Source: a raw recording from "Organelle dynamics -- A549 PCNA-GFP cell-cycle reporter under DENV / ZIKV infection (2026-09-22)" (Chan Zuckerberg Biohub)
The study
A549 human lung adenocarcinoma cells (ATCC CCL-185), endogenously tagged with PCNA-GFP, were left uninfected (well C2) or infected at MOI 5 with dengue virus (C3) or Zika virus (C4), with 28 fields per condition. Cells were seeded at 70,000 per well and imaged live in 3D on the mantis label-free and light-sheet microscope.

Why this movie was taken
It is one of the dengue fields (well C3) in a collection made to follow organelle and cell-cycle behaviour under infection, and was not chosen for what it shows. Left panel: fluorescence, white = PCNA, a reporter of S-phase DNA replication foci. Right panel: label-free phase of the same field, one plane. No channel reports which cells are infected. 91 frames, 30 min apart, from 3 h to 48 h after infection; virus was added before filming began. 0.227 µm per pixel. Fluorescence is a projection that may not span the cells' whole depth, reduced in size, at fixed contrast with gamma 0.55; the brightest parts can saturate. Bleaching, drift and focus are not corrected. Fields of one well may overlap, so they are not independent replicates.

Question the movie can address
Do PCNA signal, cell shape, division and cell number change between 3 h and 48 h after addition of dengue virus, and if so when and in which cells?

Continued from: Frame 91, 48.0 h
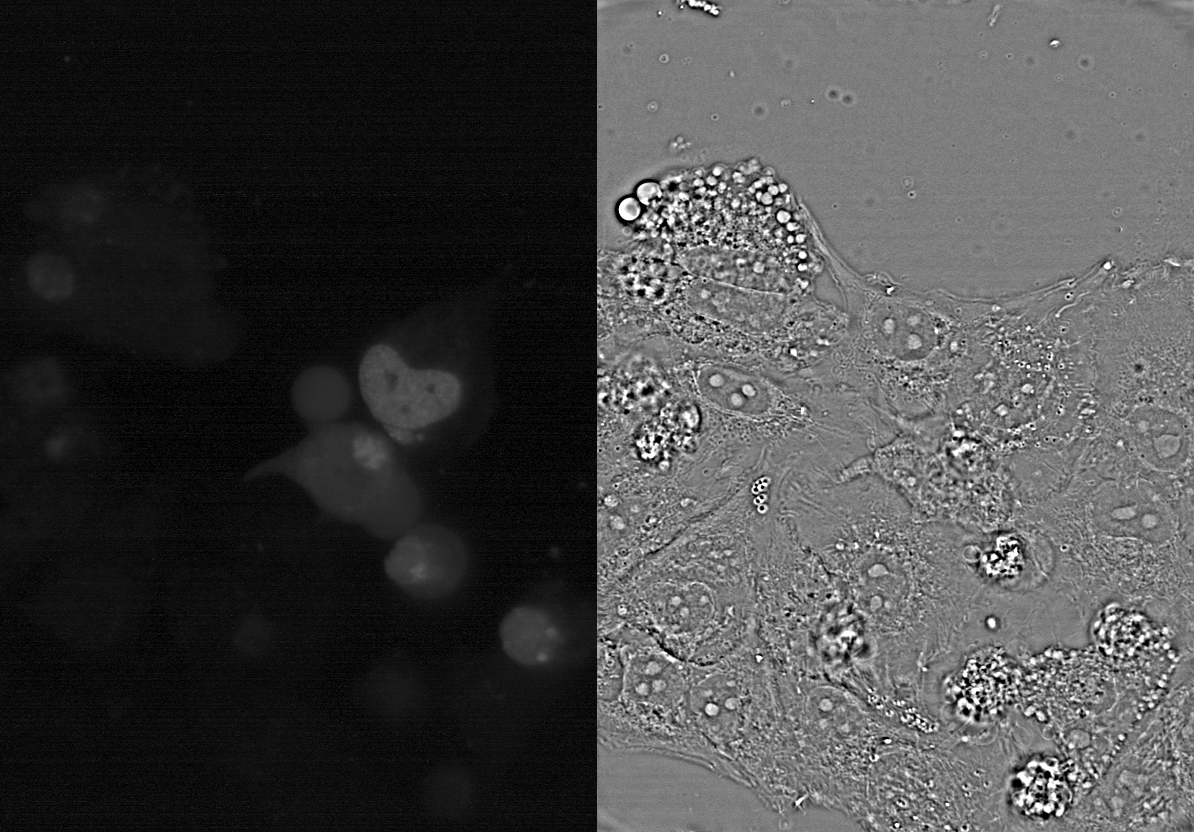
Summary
PCNA moves between a diffuse nuclear pool and replication forks, so its foci mark S phase; dengue RNA replicates in the cytoplasm and is not reported here. One cell finished late S by 5.5 h, passed through a roughly two-hour G2 and divided by 8 h. Two neighbouring cells, probably sisters, began replicating at 12.5–13.5 h and lost their foci by 20.5 h, an S phase of 7–8 h, close to the 7.2 h reported for HeLa (PMC3447815). They then showed neither foci nor mitosis, suggesting G2 arrest or cycle exit. Weakly labelled cells kept dividing until 30–31 h, one lineage completing a cycle of about 24 h.

Death began at 21.5–22 h, when two daughters of the 7.5–8 h divisions collapsed into blebs about 14 h after mitosis. More apoptosis-like deaths followed, and several corpses later ballooned as their membranes failed. From 41.5–42 h one of the paired cells died more slowly: its nucleus collapsed, PCNA flooded its cytoplasm and the cell swelled. Its partner survived with a bent nucleus. Many flat cells remained at 48 h.

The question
The movie answers partly. All four features change. PCNA foci disappear by 5.5 h in one cell and are present from 12.5 to about 20 h in the pair (3, 14 and 19.5 h frames); no clear S phase is seen later, though few nuclei are readable. Clear or probable divisions, about a dozen, fall between 6 and 31 h, and none is resolved afterwards. Shape changes are mainly mitosis and spreading before 21.5 h, then include lasting collapse and ballooning (33 and 48 h frames). Cell number appears to rise early through division, helped by migration, then deaths accumulate; no net count was made. Three uninfected fields, sampled across the same period, still showed replication foci late in the recording, grew crowded and held few obvious corpses, whereas two other dengue fields gathered ballooned corpses from about 24 h. This makes dengue the likelier cause of the deaths than imaging stress, but with one well per condition and no infection marker, no individual death can be assigned to it.

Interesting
1. The paired cells entered S within an hour of each other and both failed to divide, yet only one died. Inherited damage or a shared G2 block could explain this. The shared timing is clear; sisterhood and G2 are uncertain. A large nucleus in an uninfected field also appeared to stay smooth and undivided for over 24 h after S phase, so such arrest need not be viral. Lineage tracking from before infection, with cyclin B1 and γH2AX staining, would test it.

2. Death took at least two visible forms: rapid blebbing within 30 min, and slow nuclear collapse followed by PCNA release and swelling. Different death pathways are possible, though late apoptosis also balloons. I am fairly confident of the shapes, not the mechanisms. A live caspase-3 reporter, a membrane-impermeant dye and caspase or MLKL inhibition would separate them.

3. Cells born within two hours of each other had opposite fates: two daughters of the 7.5–8 h divisions died together at 22 h, while a daughter of the 6 h division divided again at 30–30.5 h, in near synchrony with its neighbours. Unequal infection, or inherited differences between lineages, could explain this. I am fairly confident of the lineages, followed frame by frame or at 1.5 h steps, but not of the cause. Tracking lineages with a live infection reporter across many fields would test it.

